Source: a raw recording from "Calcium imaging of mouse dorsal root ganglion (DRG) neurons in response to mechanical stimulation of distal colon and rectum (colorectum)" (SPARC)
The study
The authors keep mouse dorsal root ganglia (T12 to S1) connected to the excised colon and rectum, stimulate the gut mechanically and then chemically, and record which ganglion neurons respond and where they lie.

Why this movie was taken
It is one recording of many, made to test neurons of single ganglia for responses to gut stimuli; nobody chose it for what it shows. It films the L6 ganglion of mouse 20200930 (saline group), live ex vivo, widefield. VGLUT2 sensory neurons express GCaMP6f (brighter when calcium rises); only a small share of a ganglion's neurons serve the colon. The stimulus, read from the file name, is graded distension of the colorectum (15 to 60 mmHg); onset times are not recorded. Left: fluorescence as deposited, reduced in size. Right: the same field, aligned, showing each spot's rise over its baseline relative to its surroundings (black none, white 8%), lightly smoothed in space and time. The right panel hides whole-field changes; focus shifts, movement or drifting debris can light it up, and rings or crescents there during shifts are probably dust. 175 frames, one kept in 7 of 1225, so brief events can be missed; no time stamps (complete recordings of this series last about 30 to 35 s). Scale not recorded.

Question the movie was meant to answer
Do any neurons in this ganglion change their calcium signal during colorectal distension, and if so which, where and when?

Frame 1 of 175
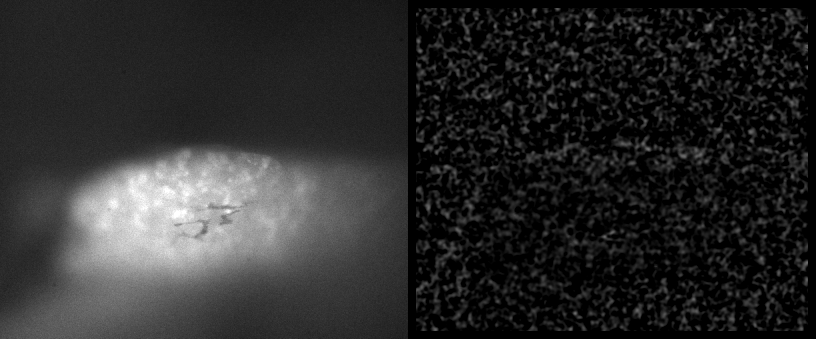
The L6 dorsal root ganglion houses the cell bodies of sensory neurons whose peripheral branches run, in part, to the colorectum and whose central branches enter the spinal cord. Here the VGLUT2 neurons carry GCaMP6f, and their somata appear as packed, rounded bright spots across the dome of the ganglion, blurring where its curved sides leave focus. The dark, branched strands across its surface are not neurons; they could be pigmented cells, vessel remnants or debris.

In colorectal afferents generally, stretch of the gut wall opens mechanically gated channels in the endings, and spikes travel along the nerve to the ganglion. When they invade the soma, voltage-gated calcium channels open and GCaMP6f brightens, so the soma reports firing that began far away in the gut. Distension from 15 to 60 mmHg should recruit low-threshold afferents first and high-threshold ones, often linked to nociception, later. Because few L6 neurons serve the colon, I would expect isolated responders.

At this moment the ganglion looks quiet: the relative-change map holds fine speckle, somewhat weaker over the bright tissue than off it, and a trace along the upper margin, with no soma-sized rise. Resting brightness differs between somata, probably through indicator level, depth and resting calcium, so a bright cell is not necessarily an active one.

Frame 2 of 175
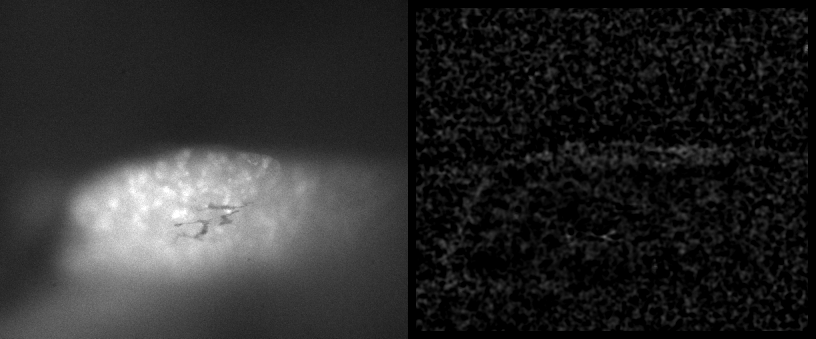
The ganglion's neurons stay quiet over this short step: no soma-sized spot rises above the speckle, and the packed somata keep the same brightness relative to one another. A faint band lies along the ganglion's upper margin, with a weaker trace down its side and thin lines along the dark surface strands. These signals follow borders where brightness changes steeply and none has the outline of a cell body. The tissue does not measurably move between the two frames, and the band was already half hidden in the noisier first one. It is therefore best read as a standing offset between the ganglion's present position or focus and the one the map takes as baseline, rather than as a new movement or as calcium entry.

If colorectal afferents are firing, their spikes are not yet raising soma calcium enough to show here. Either distension has not begun, or its pressure is still below the threshold of the neurons in focus.

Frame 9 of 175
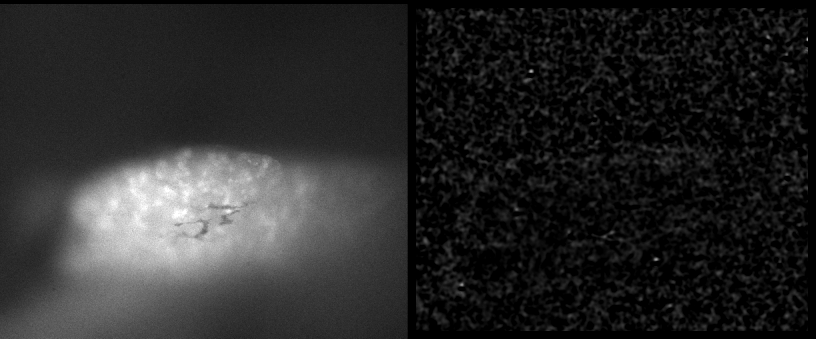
The ganglion is pulled sideways in one quick step while its neurons remain silent. It sits still for six frames, then within two frames moves by about the width of a small soma and stays there. The band along the upper margin and the trace on the strands fade with this move and no soma lights up, so they report where the tissue lies rather than calcium entry.

A few pinpoints appear after the move. They are far smaller than a soma, one lies well off the ganglion, and each pairs a bright spot with a dark one, as dust fixed in the light path does when the tissue shifts beneath it.

A sudden move that is then held fits a colorectum filled to a fixed pressure and tugging its nerve better than drifting bath flow or slow settling. This may therefore be the first distension step, although one move cannot prove it. If so, its pressure has not yet raised calcium in any afferent in focus.

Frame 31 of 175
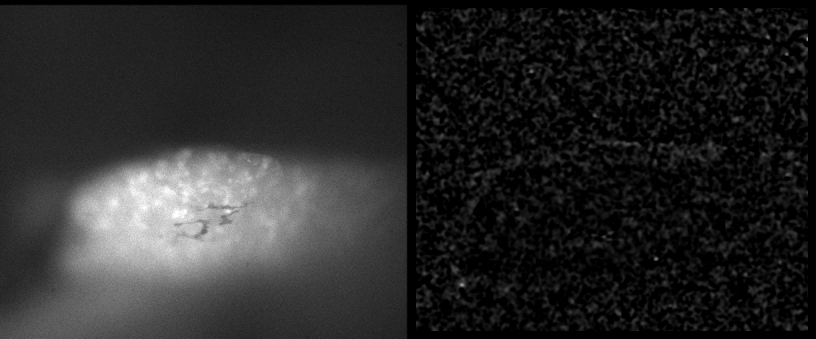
The L6 neurons still show no distension response while the ganglion is held in its displaced position. Over about four seconds (if this recording has the usual length), no soma-sized rise appears, and the somata keep their relative brightness. GCaMP6f generally brightens within a fraction of a second of a burst, so sustained firing in a focused colorectal afferent would probably have shown by now. Single spikes, or neurons deep in the ganglion, could still go unseen.

The tissue hardly moves through the interval, as a gut held at constant pressure would allow. If this is the first and lowest step, any low-threshold afferents among the focused neurons should already be firing, so their silence suggests that none lies in this plane. The margin regains a faint trace only in the last frames. The pinpoints stay in place, including off the ganglion, which supports dust over neurons.

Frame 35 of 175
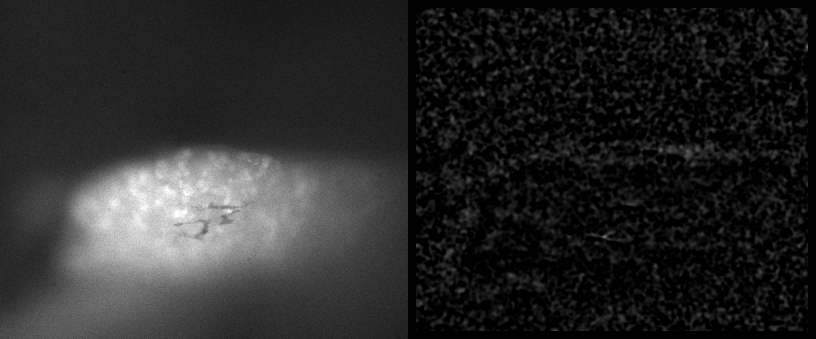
The ganglion springs back to where it began, while the L6 neurons remain quiet. About 25 frames after the first pull, close to five seconds if the recording has the usual length, the displacement is lost within two frames. Feng-laboratory protocols distend the colorectum in steps of 5 s (PMC6513768), so this is probably the release of the first step rather than a chance movement.

With the return, the faint band gathers again along the upper margin toward one shoulder, and a thin line sharpens beside the lower dark strand. Both are elongated and follow steep brightness borders, and both were there before the pull, so they mark the ganglion's resting position. A calcium rise should fill a soma and then decay there.

The scattered pinpoints, on and off the ganglion, all fade together as the tissue steps. Separate neurons would hardly switch off in unison, so this strengthens the dust explanation.

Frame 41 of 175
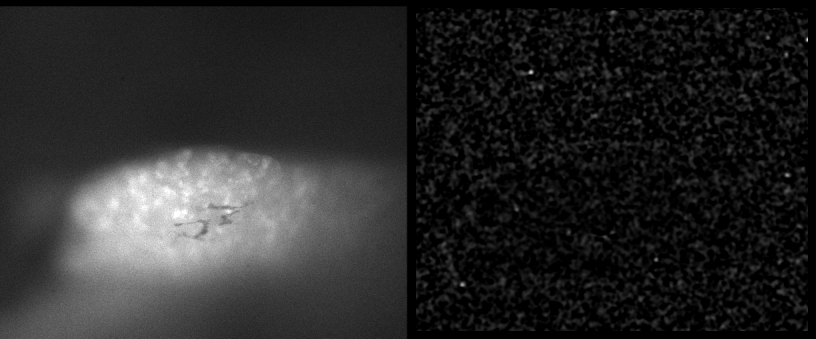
The ganglion is pulled away a second time, slightly further than before, and its neurons still give no sign of afferent firing. After about eight frames at rest, roughly a second and a half, it steps in the same direction within two frames. If the first move was a distension step, this is probably the next and stronger one, because a fuller gut should tug the nerve harder.

No soma rises above the speckle. The resting pattern of brighter and dimmer cell bodies also holds, which argues against a slow calcium build-up in any single neuron, although a rise shared by all of them would be hidden in the relative map.

The margin band lasts until the step and then sinks into the speckle, and the line beside the dark strand weakens with it. The pinpoints return in that same step, several of them well off the ganglion, as dust would when the tissue moves beneath it.

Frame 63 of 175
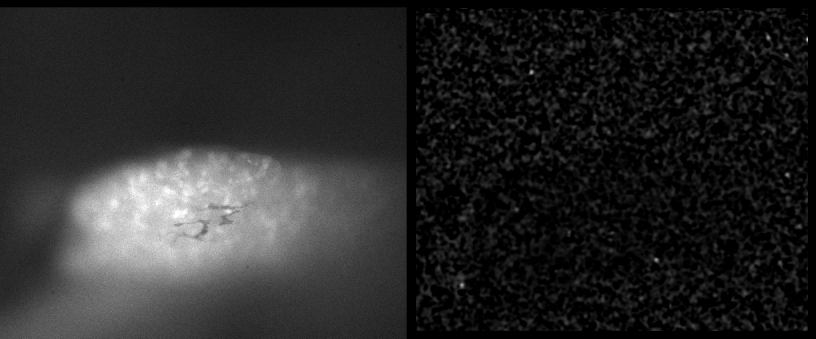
The L6 neurons stay silent while the ganglion is held still in its second displaced position. Over roughly four seconds, if the recording has the usual length, no soma rises above the speckle and the margin shows no band, so this is a clean test free of movement. The speckle is weaker over the bright tissue than off it, so a rise of several percent in a focused soma should stand out here.

If the gut is being held at a second pressure step, the neurons in focus either do not serve it or have higher thresholds. The first is plausible for most of them, because L6 neurons largely serve skin, muscle or other organs that are not being stimulated, and sensory somata generally fire little without input. Afferents out of focus, or firing too sparsely to detect, could still be active. The pinpoints keep their places, on and off the ganglion, as dust would.

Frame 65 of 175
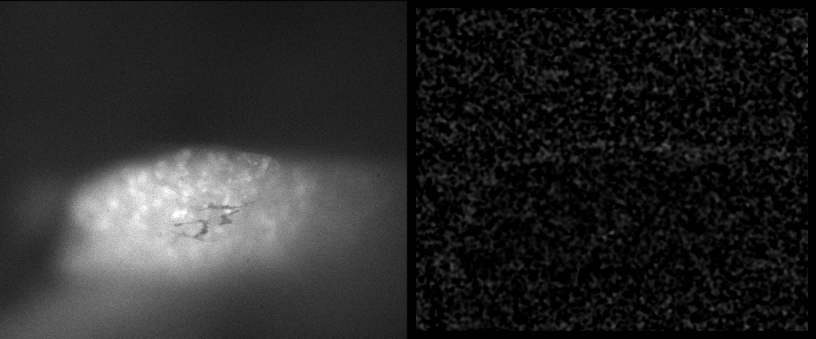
The ganglion is released again and snaps back toward its resting position while its neurons stay silent. The return comes about 25 frames after the second pull, the same hold as the first time and again close to five seconds if the recording has the usual length. Two equal holds with the second pull stronger fit a timed series of distension steps far better than bath flow or spontaneous gut contraction.

Within these two frames a faint band returns along the upper margin and runs past the packed somata onto the dimmer tissue beside them, with a small streak at the dark strands. A calcium rise in a colorectal afferent should be confined to its own soma, whereas this edge simply marks the resting position. The pinpoints, on and off the ganglion, nearly vanish in the same step, as they did at the first release.

No focused neuron has yet answered either step.

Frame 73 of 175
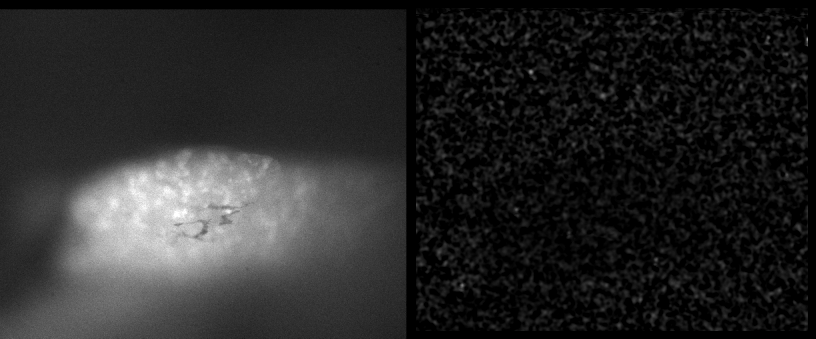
The ganglion rests for about a second and a half, if the recording has the usual length, and is then pulled a third time, further than before, as the interval ends. The rest lasts eight frames, like the earlier one, so the series keeps its rhythm: a hold of about five seconds, a short pause, and a larger pull. This is what rising distension steps would produce through the nerve.

During the rest the margin band strengthens and gathers into a patch at the shoulder, where the packed somata give way to dimmer tissue. The patch is broad enough to mimic a soma, but it is ragged, continues into a thin line along the edge, and accompanies each rest. It vanishes in one step as the tissue moves and the pinpoints return. Position explains it better than a neuron firing, though a weak, blurred responder beneath it cannot be excluded.

No soma has yet shown a clear response.

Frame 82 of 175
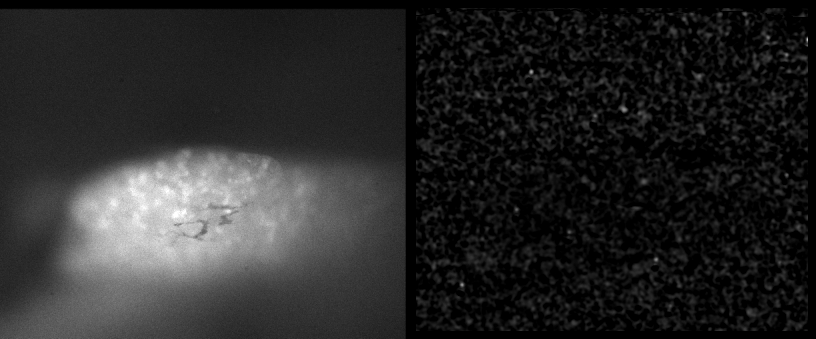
One L6 neuron begins to fire during the third pull, giving the first convincing calcium rise here. Among the packed somata, between the dark strands and the upper shoulder, a compact spot on a small resolved soma starts to brighten about half a second after the ganglion moves. It reaches about 3% above its surroundings at roughly one second, then eases to about 2% and stays raised, if the recording has the usual length.

The delay matters: dust and tissue edges change in the very step in which the ganglion moves, whereas calcium builds up over several frames as spikes accumulate in the soma. The spot is also rounded and fixed while the margin shows no band. Faint specks shifting off the ganglion are probably drifting debris and do not match it.

The same soma stayed flat through the first two pulls. If these are rising pressure steps, it behaves like a high-threshold colorectal afferent recruited only now; a spontaneous discharge at this moment would be a coincidence.

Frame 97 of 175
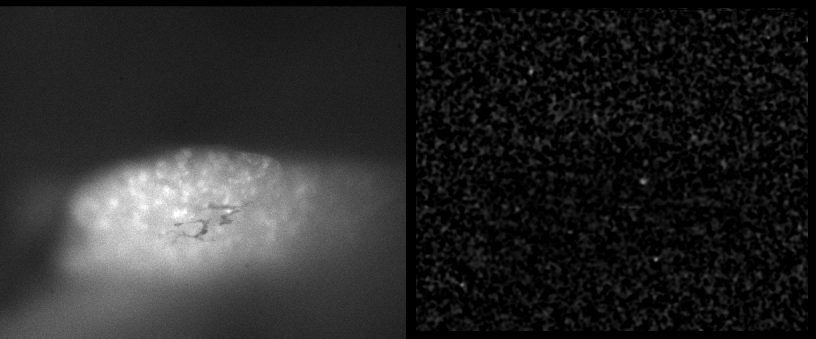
The neuron keeps firing for as long as the third pull is held. The soma between the dark strands and the upper shoulder climbs to about 4.6% above its surroundings, eases to about 3%, and rises again to about 4%, staying raised for some three seconds if the recording has the usual length. GCaMP6f would decay sooner after a single burst, so continued or repeated spiking is likely, with each spike adding calcium before the last has cleared. The waves, roughly a second and a half apart, may be bursts, but they are small.

The rise stays compact and fixed while a ragged patch drifts across the bath toward the shoulder and disappears. That patch is probably debris, and it does not cross the spot. The tissue is still until the last frame, so movement cannot supply the fluctuations.

Persistent firing suits a slowly adapting colorectal stretch afferent held under pressure. The neighbouring somata stay quiet, as expected if few serve the colon.

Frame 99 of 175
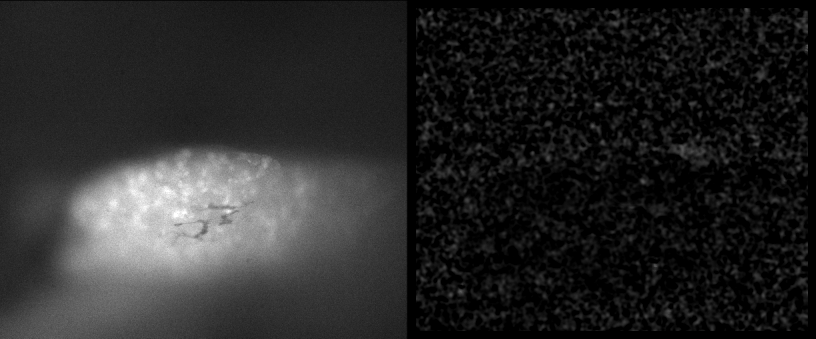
The ganglion is released from the third pull and the neuron's calcium starts to fall with it. Within two frames, about 0.4 s if the recording has the usual length, the soma drops from nearly 4% to about 2% above its surroundings. If the gut pressure has just been let go, stretch on the afferent's endings ends, spiking stops, and pumps and buffers clear the calcium.

The tissue moves in these same frames, so movement must be considered. The image position steps, the ragged patch at the shoulder returns as in each earlier rest, and the dust pinpoints collapse almost at once. The soma instead fades gradually and is still clear after the pinpoints have mostly gone, which is how clearing calcium behaves and dust does not.

The hold again lasted about 25 frames, like the first two, so activity and pull began and ended nearly together. No other soma rises.

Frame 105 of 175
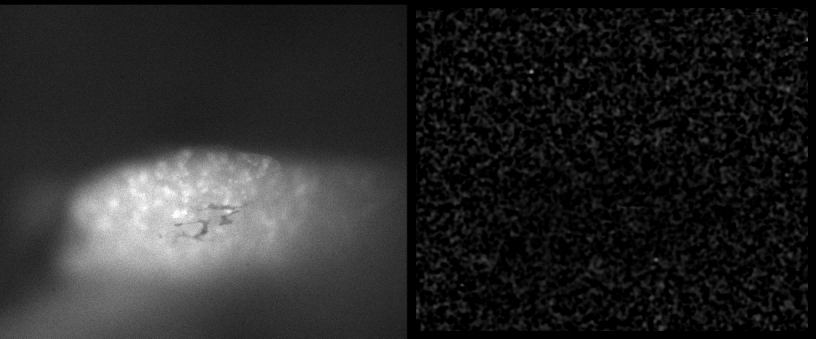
The neuron has stopped firing, or nearly so, and its soma clears the remaining calcium while the ganglion rests. The signal sinks from about 2% to the speckle over roughly a second, if the recording has the usual length. The tissue lies still at its resting position for most of that time, so this decline does not come from movement. A gradual fall lasting about a second after release is expected of calcium and GCaMP6f in a soma, whereas dust and edges changed at once.

The shoulder patch persists through the rest, thins along the upper margin and vanishes as the image position starts to step and a few pinpoints return. That is the fourth pull beginning, after the usual pause of about a second and a half. The soma is dark at this instant, which fits a neuron that needs time to respond but is too short a test by itself.

No other soma rises. One episode confined to one pull favours an afferent driven by distension over a spontaneous discharge.

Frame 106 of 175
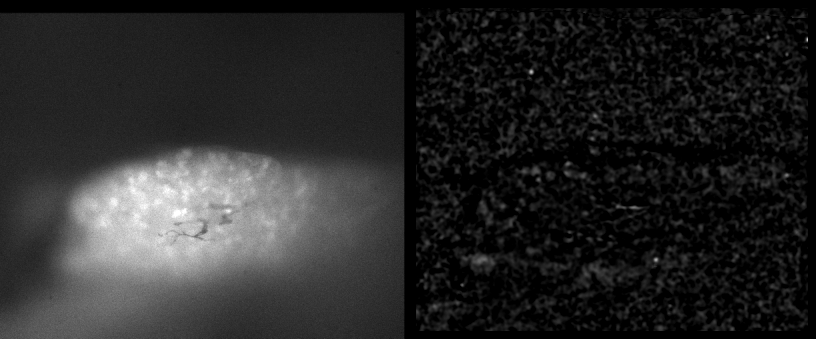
The ganglion completes its fourth and largest pull. Within one step, about 0.2 s if the recording has the usual length, it reaches a displacement about half as large again as in the third. Many somata look crisper, the lower dark strand sharpens and the upper one blurs. The tissue has therefore tilted or moved through focus as well as sideways, while the strands keep their layout. If the pulls report rising distension steps, this would be the highest pressure.

Several soma-sized patches light up weakly among the packed neurons near the upper margin. They could pass for simultaneous recruitment of afferents, but a streak at the strands and a diffuse patch on the lower flank, where no somata are resolved, appear in the same step. Sharpening bright somata against their surroundings explains all of these better than calcium entry. Individual responses beneath this cannot be excluded; rise and decay independent of the movement would be needed to show them.

The neuron that fired during the third pull does not yet clearly return, as expected if its calcium needs several frames to build up.

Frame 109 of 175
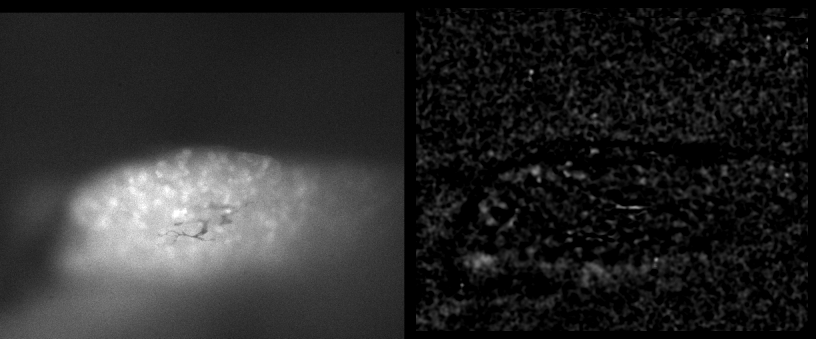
The ganglion holds its fourth displaced position without moving further, and the responding neuron probably begins to fire again. Over three steps, about half a second if the recording has the usual length, the soma between the dark strands and the upper shoulder climbs to between 2 and 3% above its surroundings. It is still no brighter than the movement patches around it, so this rise is only suggestive by itself, but its delay after the pull repeats that of the third.

The patches near the upper margin, the streak at the strands and the diffuse areas on the lower flank, where no somata are resolved, appeared with the pull itself and now level off. A broken ring also forms at the rounded end of the ganglion. A firing neuron should fill with signal, since calcium entering the soma raises GCaMP6f throughout it, whereas this ring stays dark in the middle. A dark band just outside the ganglion's edge deepens, as a displaced or sharpened border would produce.

Other real responses could be masked by these focus changes.

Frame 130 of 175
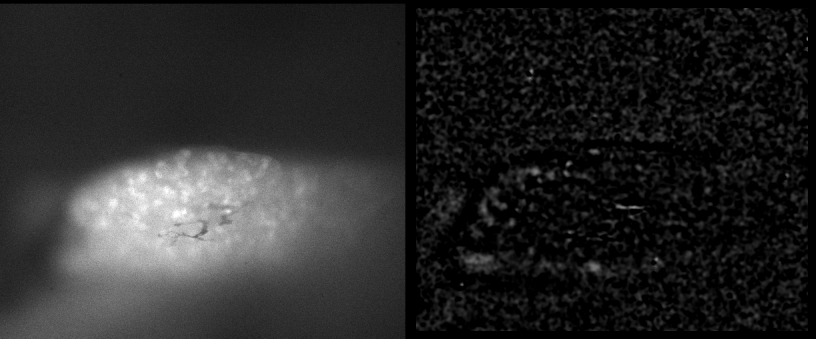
The same neuron now gives its strongest response, so it has answered both of the two largest pulls. The soma between the dark strands and the upper shoulder reaches about 6% above its surroundings some one and a half seconds after the fourth pull, if the recording has the usual length, compared with under 5% in the third. It eases, rises again to about 5%, and then falls to between 1 and 3% while the ganglion is still held. Strong early firing that wanes under a maintained stimulus is adaptation, with a second burst superimposed; gut contraction around the distending fluid could add such a burst.

This soma separates clearly from movement: it rises later than the broken ring, the strand streak and the flank edge, and it loses most of its signal while they stay nearly steady. It disappears as the image position steps and the tissue is released, about 25 frames after the pull.

A larger response to the stronger stimulus is what a high-threshold colorectal afferent should show. No other soma separates from movement.

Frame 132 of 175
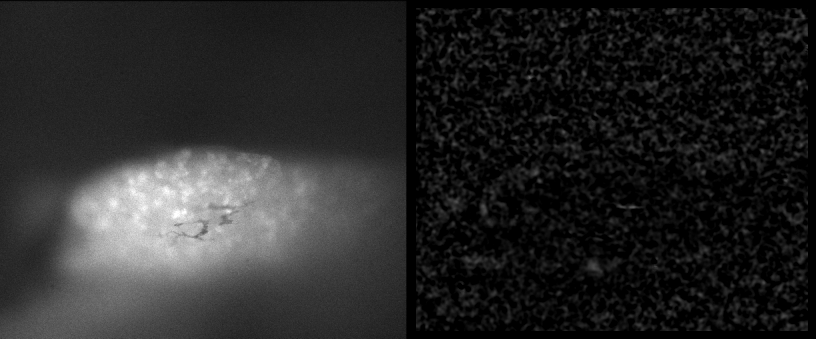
The ganglion springs back to rest from the fourth pull, while its neurons show no new calcium rise. Over two steps, about 0.4 s if the recording has the usual length, the broken ring, the strand streak and the elongated flank patch fade together, and the upper dark strand refocuses. Separate neurons would hardly clear calcium in such unison, so this is tissue returning towards its earlier position and focus as the gut's pull on the nerve ends. The hold matched the earlier three in length.

One compact, blurred patch on the lower flank lags: it stays nearly as bright at first while the ring weakens, then dims but remains visible. A neuron firing below focus could leave such a lingering signal, but it belongs to the set of patches that rose with the pull, so incomplete refocusing is likelier. Persistence after the other movement signals vanish would favour either a neuron or tissue that has not recovered its shape.

The responding soma stays near the speckle, its firing having mostly adapted before the release.

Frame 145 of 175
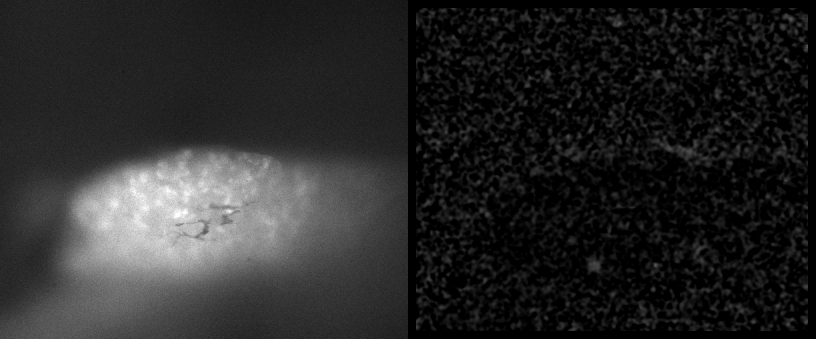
The ganglion lies at its resting position, back where it began before the first pull, yet a compact patch on its lower flank outlasts the other movement signals. The broken ring sinks to faint remnants and the strand streak dwindles to a trace, while the patch falls to just over half its peak and then stays fixed without clear decay for over two seconds, if the recording has the usual length. A neuron below focus could do this only by continued spiking after the pull has ended. Tissue that has not fully recovered its shape or focus, or displaced surface debris, is likelier, because the patch arose with the largest pull and no soma is resolved there.

The shoulder patch and margin band return as well, and they have marked every rest between pulls, so they indicate position and not fresh movement. The pause is already longer than the earlier ones, so the series of pulls may be over. The responding soma near the strands stays dark, as expected of an afferent whose stimulus has been removed, and no focused soma shows a new rise.

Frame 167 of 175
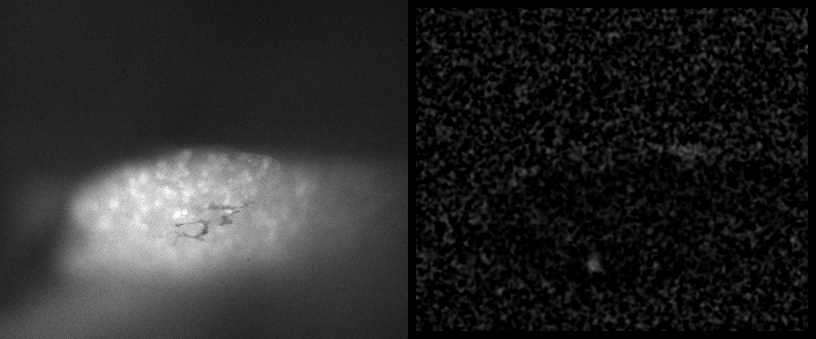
The L6 ganglion stays at rest, with no new pull and no neuron responding. For about four seconds, if the recording has the usual length, it keeps its position, and the shoulder patch and margin band persist as they did in every rest between pulls. The quiet after the fourth pull supports a stimulus series of four steps that is now over.

The compact patch on the lower flank also stays fixed at an unchanging level. A neuron below focus could hold its calcium up this long only by firing steadily, since GCaMP6f would otherwise decay, and it would have to do so after the gut's pull has ended. With no soma resolved there and no rise-and-decay cycle, a small lasting change in the shape or focus of the tissue after the largest pull is the better explanation.

The responding soma near the strands stays dark, so it shows no ongoing discharge at rest. This weighs against spontaneous bursting as the source of its earlier activity.

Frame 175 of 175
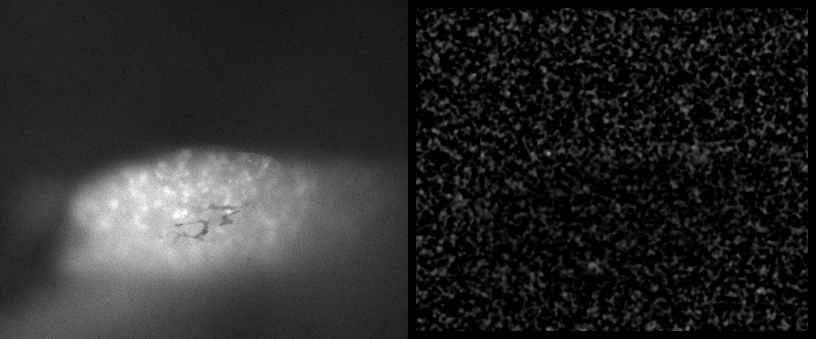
The L6 ganglion remains at rest as the recording ends, and no neuron newly raises its calcium. The compact patch on the lower flank and the shoulder and margin signals hold their levels over about a second and a half, if the recording has the usual length; the last frame is noisier everywhere, bath included, which hides the patch rather than dimming it. A patch this steady behaves like a lasting change in tissue shape or focus, not like a neuron whose firing waxes and wanes.

The responding soma between the dark strands and upper shoulder stays dark to the end. It was active only during the third and fourth pulls, began after a delay each time, responded more strongly to the larger pull, and has been quiet for the roughly nine seconds since. This is the pattern expected of a high-threshold colorectal afferent driven by graded distension. The pulls are only a stand-in for the missing pressure record, however, and traction on the nerve itself could also have excited the axon.

